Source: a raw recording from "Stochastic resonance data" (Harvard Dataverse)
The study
The authors inject sine-wave or noise currents of different amplitudes into isolated rabbit sinoatrial node (heart pacemaker) cells under perforated-patch current clamp while imaging calcium, to examine the role of stochastic resonance in these cells.

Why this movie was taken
It is one 25 pA white-noise trial among many, not chosen for what it shows. No current noise from 0 to 10 s (frames 1-250, its own baseline); noise through the pipette from 10 to 20 s (frames 251-500). No drug is listed; voltage is not shown. Left: calcium indicator fluorescence (dye not recorded), grey, fixed contrast. Right: same field as smoothed dF/F, black 0 to white 0.99, relative to each pixel's slowly varying 25th percentile; movement or focus shifts also show here. 500 frames, 40 ms each, each averaging 4 camera frames (100 per second, inferred from the voltage trace), binned 2x2. Pixel size unknown. Other cells or debris may be in view; the bright round object is not identified. Straight horizontal steps or a fine grid are probably camera artefacts. Brightness is not comparable between movies.

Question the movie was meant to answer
Does the cell's calcium signal change over time, and does its activity differ between the baseline and the noise period?

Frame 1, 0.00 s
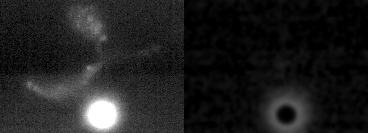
The system is an isolated rabbit sinoatrial node cell, a pacemaker cell that needs no outside trigger to fire. In such cells generally, ryanodine receptors in the sarcoplasmic reticulum release small local calcium signals during diastole. Sodium-calcium exchange turns these into inward current that, together with the funny current and L- and T-type calcium channels, drives the membrane to threshold. The action potential then lets calcium in and triggers a cell-wide transient, which SERCA and the exchanger clear. Some isolated node cells are dormant, giving only local releases. White noise injected from 10 s will test whether random current can lift a cell's weak drive across threshold; the first 10 s show what it does alone.

Now the slender, curved crescent and the mottled body joined to it by a thin strand sit near their resting calcium level, with almost no dF/F above background. They may be one bent cell or several touching; the frame cannot settle this, nor show which is patched. One quiet frame fits either a dormant cell or a pause between beats. The round object's surroundings are raised above their baseline, while its core probably reads zero because the camera is saturated there. It may be a rounded, dye-loaded cell, but its halo could spill light onto the crescent.

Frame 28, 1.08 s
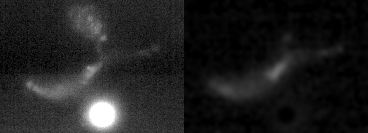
The crescent fires a calcium transient without any injected noise, so this cell is not silent at baseline. A faint, brief rise confined mainly to the neck at about 0.60 s fades first, probably a small ryanodine receptor release. Calcium then stays near rest until 0.96 s. The neck brightens first, at 1.00 to 1.04 s, and by 1.08 s calcium is raised along the whole crescent and out into the thin process beyond the neck. A rise this widespread within about 0.1 s probably reflects an action potential opening L-type channels and triggering sarcoplasmic reticulum release throughout the cell, although voltage is not shown. The crescent keeps its outline, so movement is an unlikely cause. The neck's head start and larger dF/F may mean denser release sites, or a local release there that helped reach threshold.

The mottled body stays quiet. A faint rise beside it sits at the end of the strand that joins the two, so that strand is probably a branch of the firing cell and the body a separate, poorly coupled one. The round object's halo fades through the interval regardless of the crescent's rise, so it does not report this beat; bleaching or a slow change in that object could explain it.

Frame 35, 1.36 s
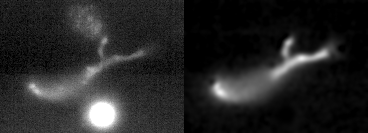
The cell completes a whole-cell calcium transient and contracts in response. Calcium climbs in the crescent, neck and both thin branches from 1.08 to about 1.20 s. The neck keeps a slight lead and the branches trail by only about 0.03 s at half-rise, so no slow front crosses the cell. That favours an action potential synchronising sarcoplasmic reticulum release over a calcium wave, although voltage is not shown.

Shortening follows the calcium rise: from about 1.20 s the long process tip pulls inward and the crescent's far end shifts toward the middle, leaving dark spots where they had been. Calcium binding troponin C probably drives this. By 1.36 s the far end has begun to relax. The crescent body and neck pass their peak at about 1.20 s and fall together, presumably through SERCA and sodium-calcium exchange; the far end and branches stay high longer, but movement inflates dF/F there.

The strand brightens with the crescent while the mottled body does not, which supports the strand being a branch of the firing cell.

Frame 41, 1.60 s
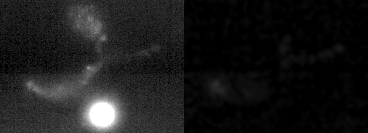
The cell clears its calcium and relaxes, completing one unaided beat. Calcium falls smoothly throughout the crescent, neck and both branches, losing more than half of its 1.36 s level in the crescent body and neck by 1.44 s and nearing rest by 1.60 s. SERCA pumping calcium back into the sarcoplasmic reticulum, together with sodium-calcium exchange, probably drives this; exchange also carries inward current that helps early diastolic depolarisation in node cells generally.

The neck, which led the rise, loses its small remaining lead over the mid-crescent by about 1.52 s; its excess was partly movement as the neck shortened. The crescent's far end is slowest, reaching the same fraction of its peak about 0.1 s later than the neck, perhaps through weaker pumping or later relaxation. The long process re-extends and the dark spots at both ends vanish by about 1.44 s, while some calcium signal remains, as expected when troponin C releases calcium.

Only faint residues persist, mainly at the crescent's far end and process tip. No new local release appears, so the cell is in early diastole. The mottled body stays unresponsive.

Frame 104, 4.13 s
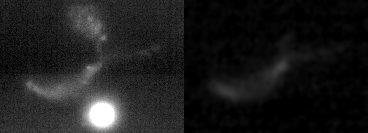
The cell spends this interval in diastole, making a series of weak calcium releases and no second beat. A faint release near the neck starts at about 1.8 s. From 2.1 s calcium rises where the crescent meets the neck and in the mid-crescent, and at 2.32 s a small spot lights deeper in the neck, so activity shifts along the cell over about a quarter of a second. Ryanodine receptors probably recruit their neighbours by calcium-induced release, as described in rabbit node cells (PMC11592670). A stronger neck-led release peaks at 3.21 s and spreads only into the adjoining crescent.

After a small neck spot at about 3.9 s, calcium rises weakly across the crescent, neck and both branches, peaking at 4.09 to 4.13 s. This rise is cell-wide, but reaches less than a fifth of the full beat's size and neither end of the cell shortens. It is therefore a weaker transient, either several local releases falling together or a small depolarisation that failed to become a full beat. Exchanger current from such releases may carry the membrane part of the way to threshold. The mottled body remains quiet.

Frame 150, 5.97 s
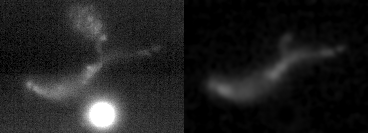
The cell builds up a string of local releases, then launches another whole-cell calcium transient, still without injected noise. The weak 4.13 s rise fades by about 4.5 s; apart from a small signal at the crescent's far end near 4.7 s, calcium stays near rest until 5.1 s. A neck release follows at 5.25 s, then releases at the far end and in the neck together at 5.57 s.

From about 5.7 s calcium creeps up throughout the cell, strongest in the neck and far end, and holds a low plateau until 5.93 s. At 5.97 s it steps up everywhere, yet is still well below the first beat's peak and the cell has not shortened, so this is an early upstroke. In rabbit node cells, local releases that crowd together late in diastole produce a similar calcium rise and speed depolarisation (PMC3695077). Their exchanger current probably helps here too, though without voltage the slow rise could equally result from depolarisation opening L-type channels.

No beat occurs between 1.2 s and this one, so the baseline rhythm is slow, with weak releases filling the long pause. The mottled body again does not respond.

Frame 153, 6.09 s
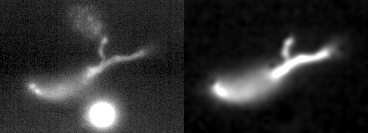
The cell fires a full beat unaided and begins to contract. Calcium makes its steepest jump within one 40 ms frame, by 6.01 s, rising in the crescent, neck, strand and long process almost together; the branches trail by only about 0.02 s. That synchrony favours an action potential opening L-type channels and triggering sarcoplasmic reticulum release throughout the cell, pending voltage.

The neck and mid-crescent peak by about 6.05 s and the neck is slightly lower by 6.09 s, suggesting that removal there already matches or exceeds release. The far end and branches go on rising to 6.09 s; their larger surface relative to volume may matter, though movement now adds to dF/F. The long process tip and the crescent's far end both pull inward from about 6.05 s, so shortening again lags calcium, as expected if troponin C drives it. The mottled body stays quiet.

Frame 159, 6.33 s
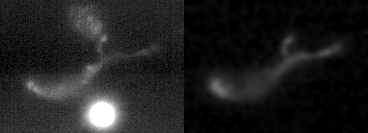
The cell clears its calcium and relaxes, ending the beat without injected noise. Calcium holds near its peak until about 6.13 s, then falls fastest between 6.17 and 6.29 s. The neck and crescent body fall together and lead, while the long process, strand and far end stay high to about 6.17 s. By 6.33 s only a weak signal remains, strongest at the crescent's far end. Calcium declines throughout the cell with no travelling front, as expected if SERCA and sodium-calcium exchange take over once release ends.

The far end and process tip move outward from about 6.25 s and are almost back by 6.33 s, their dark spots vanishing while calcium is still somewhat raised. Relaxation thus follows the fall, consistent with calcium leaving troponin C. Some residual signal at the ends may still reflect movement.

The mid-crescent spends about 0.26 s above half its peak, the same as in the first beat, so release and removal are very alike in the two. The mottled body stays quiet.

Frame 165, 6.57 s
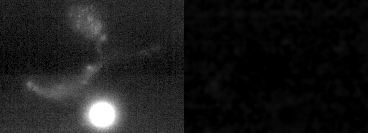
The cell finishes clearing its calcium and enters diastole, about half a second after the upstroke at 6.01 s. The fall is quick to about 6.41 s, then slows into a faint tail that is almost gone by 6.53 s. This is the shape expected when SERCA and sodium-calcium exchange slow as their substrate runs down.

The neck reaches rest by about 6.45 s, only a frame or so before the mid-crescent and long process, while the crescent's far end lags it by about 0.1 s, as in the first beat. The strand is as thin as the long process yet clears more slowly, so geometry alone does not set these differences; local pump or exchanger density may matter. The far end now holds still, so its late signal is probably real residual calcium rather than movement.

No local release follows, even at the neck. Ryanodine receptors may still be refractory while the sarcoplasmic reticulum refills, though signals below the display's floor would be missed.

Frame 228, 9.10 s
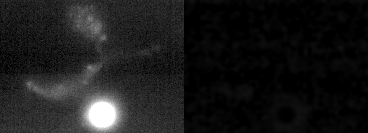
The cell stays in a prolonged, weakly active diastole, releasing calcium in bouts and firing no beat. Calcium is at rest just after the last beat, a faint neck spot returns at 7.2 s, and another from 7.4 s grows into a broader rise that peaks at 7.54 s, strongest in the neck and adjoining crescent and faint in both branches. Separate spots light in the neck and mid-crescent at 7.86 s, and a small neck release at 8.54 s is followed by a second broad, neck-led rise at 8.74 s. Calcium is flat again by 9.10 s.

Both broad rises stay below a fifth of a beat's size and the outline stays still, so they are weak transients and not movement. The neck's repeated activity suggests a favoured ryanodine receptor release site, active again once the sarcoplasmic reticulum has probably refilled. Calcium-induced release appears to recruit neighbouring sites, but the resulting exchanger current may be too small or poorly synchronised to reach threshold. The mottled body stays quiet.

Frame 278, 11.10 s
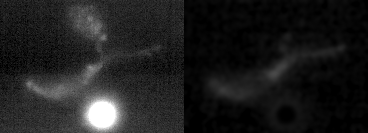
The cell carries its weak, irregular calcium cycling into the noise period, then raises calcium throughout. Before noise starts, two broad, weak rises peak at 9.42 and about 9.74 s, strongest in the neck, with signal in the crescent and processes. Calcium is back near rest at 9.9 s, and apart from a barely visible flicker at 10.15 s it stays there until about 10.5 s, so noise onset produces no obvious immediate response.

A faint release near the neck at 10.62 s is followed by a weak rise at both the neck and the far part of the crescent, peaking at 10.82 s. It sinks by 10.94 s without shortening, and by 11.10 s calcium is climbing again in the neck, crescent and long process. Local ryanodine receptor releases may be recruiting the cell, with the 25 pA current perhaps adding depolarisation.

The modest 11.10 s signal could be an early upstroke, as at 5.97 s, or another weak transient; the still outline argues against movement. A similar build-up of releases preceded the unaided 6 s beat, so this one cannot be credited to noise. The mottled body stays quiet.

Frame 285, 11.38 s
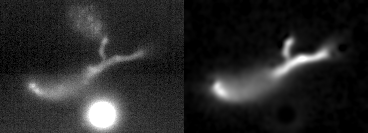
The cell fires its first full beat of the noise period, about 1.1 s after noise began, and contracts. The modest signal at 11.10 s was therefore an early upstroke. Calcium climbs in the crescent, neck, strand and long process almost together, passing half its peak near 11.15 s, with no slow travelling front. This again favours an action potential synchronising sarcoplasmic reticulum release, pending voltage.

Shortening lags calcium, as in the baseline beats: the process tip and the crescent's far end pull inward from 11.22 s, and a dark spot marks the tip's vacated position by 11.30 s. The neck passes its peak at about 11.22 s and the mid-crescent at about 11.26 s as removal overtakes release, while the far end and branches stay high to about 11.34 s, partly through movement. By 11.38 s the fall is general, but the process is still shortened.

The 25 pA current may have helped reach threshold, but the beat's size and shape match unaided ones, so one event cannot show a noise effect. The mottled body stays quiet.

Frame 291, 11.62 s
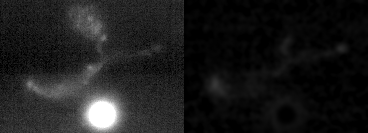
The cell clears its calcium and relaxes, ending this beat much as it ended the baseline ones. Calcium falls fastest to about 11.50 s, in crescent, neck and branches together, then slows to a faint tail by 11.62 s. SERCA and sodium-calcium exchange probably drive this. The long process re-extends, its dark spot gone by 11.46 s and its tip back out by about 11.54 s, while some calcium remains, consistent with calcium leaving troponin C.

The neck and mid-crescent decline almost in step, while the far end again lags by about 0.1 s and keeps the clearest residue, so the slow far end recurs under noise.

The beat lasts about half a second from its early rise at 11.10 s, and the mid-crescent spends about 0.26 s above half its peak, as in both baseline beats, so noise does not visibly prolong it. No second release interrupts the decay, perhaps because channels and ryanodine receptors are refractory. The mottled body stays quiet.

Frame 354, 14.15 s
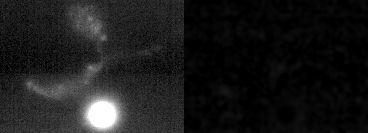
The cell returns to diastole and releases calcium locally, with one release that travels along the crescent, and it fires no beat. After rest to about 12.0 s, a small mid-crescent spot at 12.15 s is followed by neck releases at 12.35 and 12.6 s. A sharp spot at 12.95 s sits nearer the branch point, so the neck probably holds more than one ryanodine receptor release site.

At 13.07 s calcium rises in the mid-crescent while most of the neck is still near rest. The peak then moves toward the neck, which is highest at 13.31 s, while the rest of the cell rises only weakly. A shift taking about a quarter of a second is far slower than the beats, whose upstroke passes nearly everywhere within 0.05 s. It looks like a local calcium wave, with each site triggering the next by calcium-induced release as described in rabbit node cells (PMC11592670), not an action potential.

Weaker broad rises follow at 13.6 and 14.07 s. None brings shortening, and calcium is almost at rest by 14.15 s. Travelling activity of this kind also appeared near 2.2 s without noise, so injected current is not needed to explain it. The mottled body stays quiet.

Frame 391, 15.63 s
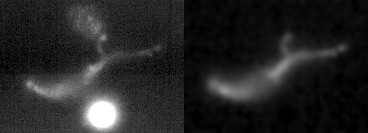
The cell makes a run of weak calcium releases, then fires another whole-cell transient, the second beat of the noise period. After the brief quiet at 14.2 to 14.4 s, small rises involve the neck and crescent at 14.47 and 14.83 s, and a lower, longer bout lasts from about 15.0 to 15.4 s, with the far end, crescent and long process taking part. All stay far below a beat's size, so more than four seconds of noise have raised no beat since the one at 11.1 s.

Calcium is close to rest again at 15.51 s. The neck and crescent then brighten at 15.55 s, the neck slightly ahead, and by 15.63 s calcium is raised in the crescent, neck, strand and long process to roughly half a beat's height. This spread within about 0.1 s favours an action potential triggering sarcoplasmic reticulum release throughout, pending voltage. The process is still extended, without a dark spot at its tip, so this is the upstroke, before shortening.

Diastolic ryanodine receptor releases, through exchanger current, may have moved the membrane toward threshold, as before the unaided 6 s beat, and injected current may have completed the step; calcium alone cannot separate them. The mottled body stays quiet.

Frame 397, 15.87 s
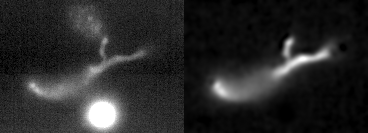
The cell carries this beat through its calcium peak, contracts and begins removing calcium. Calcium nearly doubles between 15.63 and 15.67 s, in the crescent, neck, strand and long process together, which again favours an action potential synchronising sarcoplasmic reticulum release, pending voltage.

The neck peaks by about 15.67 to 15.71 s and the mid-crescent by about 15.71 s, and both then decline, while the far end, strand and long process stay high to about 15.83 s, partly through movement. By 15.87 s the neck has fallen well below the long process. Removal by SERCA and sodium-calcium exchange therefore overtakes release first in the neck and crescent body.

Shortening lags calcium: the process tip pulls inward from 15.71 s and remains shortened at 15.87 s. The strand straightens and its tip draws slightly away from the mottled body, which neither moves nor brightens, further supporting a separate cell.

The sequence matches unaided beats, so injected current may affect when the cell fires, but does not visibly alter the beat itself.

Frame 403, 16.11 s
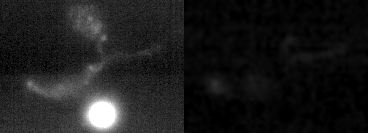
The cell clears its calcium and relaxes, ending its second beat of the noise period. Calcium falls in the crescent, neck, strand and long process together, fastest to about 15.99 s, then slows into a tail nearly at rest by 16.11 s. SERCA and sodium-calcium exchange probably drive this, slowing as free calcium runs down.

The long process re-extends while calcium is still raised: the dark spot at its vacated tip is gone by about 15.99 s and the tip is nearly back out by 16.03 s. As calcium leaves troponin C, elastic recoil probably restores its length. The strand also settles back toward the mottled body, which stays quiet.

The neck and mid-crescent reach rest within a frame of each other, and the far end trails them by about 0.1 s. This order now recurs in baseline and noise beats, so the slow far end looks like a stable local property.

From early rise to near rest, the beat lasts about half a second, like the 6.01 s beat. Noise therefore does not visibly prolong recovery, and no second release interrupts it.

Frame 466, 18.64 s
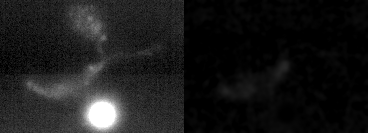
The cell goes back to weak, mostly neck-led calcium cycling after its beat, and the injected noise does not turn these releases into another beat. A small spot lights in the neck at about 16.5 s, roughly 0.8 s after the beat's peak, probably ryanodine receptors releasing again as the sarcoplasmic reticulum refills. A mid-crescent spot follows at 16.6 s, and small releases in the neck and mid-crescent continue to 17.2 s. At 17.43 s calcium is raised in the neck and along the crescent, but barely in the branches, and it is flat by 17.6 s. A similar broad, weak rise peaks at 18.08 s.

Both broad rises reach a small fraction of a beat's size and are gone within about 0.3 s, without shortening. They are probably local releases that failed to trigger a full action potential. The 3.21 s release at baseline was also neck-led and incomplete, so noise is not required for such events.

A faint neck signal returns near 18.45 s, then the neck and crescent rise together at 18.64 s. This could be another weak transient or an early upstroke. The outline is still, and the mottled body stays quiet.

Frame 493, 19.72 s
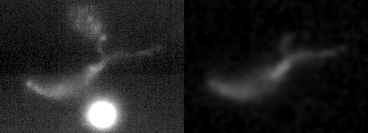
The cell makes two brief, weak calcium rises that die away, then launches a whole-cell transient. The 18.64 s rise peaks at 18.68 s and is gone by about 18.84 s, so it was a weak transient, not an early upstroke. After near rest at 19.16 s, calcium rises within two frames in the neck, crescent and faintly the long process, peaking at 19.36 s, yet is flat by 19.56 s, far shorter than a half-second beat. It reaches only about an eighth of a beat's size, with no shortening. Such a broad, short rise could be a small depolarisation opening a few L-type channels with little sarcoplasmic reticulum release, and injected current could produce one. Spread alone therefore does not prove an action potential.

The next rise starts in the neck and crescent at 19.68 s. By 19.72 s calcium is modestly raised everywhere, including the strand, with the process still extended, so this is probably an early upstroke before shortening. The three completed beats and this rise are spaced 4 to 5 s apart before and during noise, which is too few to show a noise effect. The mottled body stays quiet.

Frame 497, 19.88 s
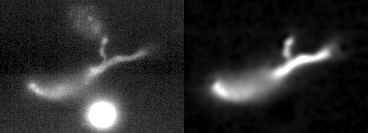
The cell turns this rise into a full beat and contracts, the third during noise. Calcium jumps by 19.76 s in the crescent, neck, strand and long process together. No slow travelling front appears, again favouring an action potential synchronising sarcoplasmic reticulum release, pending voltage.

The neck peaks at about 19.80 s and then declines, and the mid-crescent slips slightly from about 19.84 s, as removal overtakes release. The far end and branches climb to 19.88 s, partly through movement. The process tip starts to pull inward at 19.80 s and the far end by 19.84 s, so shortening again lags calcium. The strand straightens beside the mottled body, which stays quiet.

Full beats start about 4.9 and 5.2 s apart up to the first noise beat, then 4.5 and 4.1 s apart, with no other beats between them. Noise may slightly hasten firing, but so few intervals cannot separate this from drift or chance.

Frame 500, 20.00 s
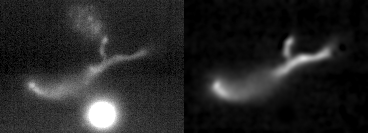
The cell passes from release to removal and starts clearing calcium, but the recording stops before it relaxes. The neck and crescent body lead the fall from 19.88 s, while the far end and long process stay high to about 19.92 s. By 20.00 s the decline is general, and the neck is well below the process just beyond it. SERCA and sodium-calcium exchange probably drive this. The process tip remains pulled in, its vacated spot still dark at 20.00 s, so shortening again outlasts the calcium peak, as expected while troponin C still holds calcium. The mottled body stays quiet.

Overall, the cell's calcium clearly changes over time: full beats every 4 to 5 s alternate with local releases and weaker transients, both before and during noise. Two beats at baseline and three of similar form during noise show no convincing difference, and neck releases between beats are about equally frequent in the two periods. Missing voltage leaves a small effect on timing possible, and one trial cannot test stochastic resonance.

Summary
An isolated sinoatrial node cell generates its own calcium cycle. In such cells generally, diastolic ryanodine receptor release feeds sodium-calcium exchange current that, with membrane pacemaker channels, drives the cell to threshold (PMC3695077). The action potential then triggers cell-wide sarcoplasmic reticulum release.

Here the crescent, with its neck, long process and strand, produces exactly five full beats, starting near 1.0, 6.0, 11.1, 15.6 and 19.7 s. In each, calcium passes half its peak throughout the cell within about 0.05 s, with the neck first or nearly so and the branches just behind. Shortening follows, shown by the retracted process tip at 15.87 and 20.00 s. Calcium then falls, probably through SERCA and the exchanger, with the crescent's far end last. The cell re-extends within about half a second of the beat's start; the recording ends before the last relaxation.

Between beats the cell makes local releases, most often in the neck (5.25, 12.35, 12.95 s), and weaker, broader rises (such as 4.09, 8.74, 17.43 and 19.36 s), with short rests. The mottled body never visibly responds, so it is probably a separate, uncoupled or unhealthy cell.

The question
Does calcium change over time? Yes, clearly: compare rest at 0.00 s with the early upstroke at 5.97 s and the contracted cell at 15.87 s.

Does activity differ between periods? Not convincingly. Two full beats occur at baseline and three during noise, all of similar form: the mid-crescent stays above half its peak for about 0.26 s in each. Clear neck releases outside beats number twelve in each period, about 1.4 and 1.5 per second, though the count depends on the threshold chosen. Onset intervals of about 4.9, 5.2, 4.5 and 4.1 s hint at slightly faster firing under noise, but the 11.10 s beat began only a second after noise onset, and drift or chance fits equally well. A larger change would have been seen: in recording 576, a cell silent at baseline starts firing soon after noise of the same amplitude begins, though it keeps firing after the noise stops. Voltage is not shown, and one amplitude in one trial cannot test stochastic resonance.

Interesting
1. Weak calcium rises come in two forms. Some are broad and almost simultaneous, then die within about 0.4 s without visible shortening (17.43, 19.36 s); others travel, as from the mid-crescent to the neck between 13.07 and 13.31 s. The first may be failed action potentials or coinciding releases, the second local waves of calcium-induced release. I am fairly sure both occur, but unsure of their cause. Aligning them with the recorded voltage, or repeating under voltage clamp, would separate these.

2. The neck releases calcium repeatedly between beats and is first or nearly first to rise in every full beat. Dense ryanodine receptors there could make it a favoured trigger site. I am moderately sure of the pattern, though thickness affects dF/F. Line scans with contraction blocked, then immunostaining for ryanodine receptors and the exchanger, would test it.

3. Full beats recur every 4 to 5 s, although local releases resume within about 0.7 to 0.9 s of a beat's peak. Release sites therefore recover long before the next beat, so weak membrane drive or poor synchrony of releases may limit firing more than refilling does. This is tentative, from four intervals. Caffeine pulses at set delays after a beat would measure refilling, and low-dose isoprenaline should shorten the interval under either explanation, so store measurements are needed alongside it.

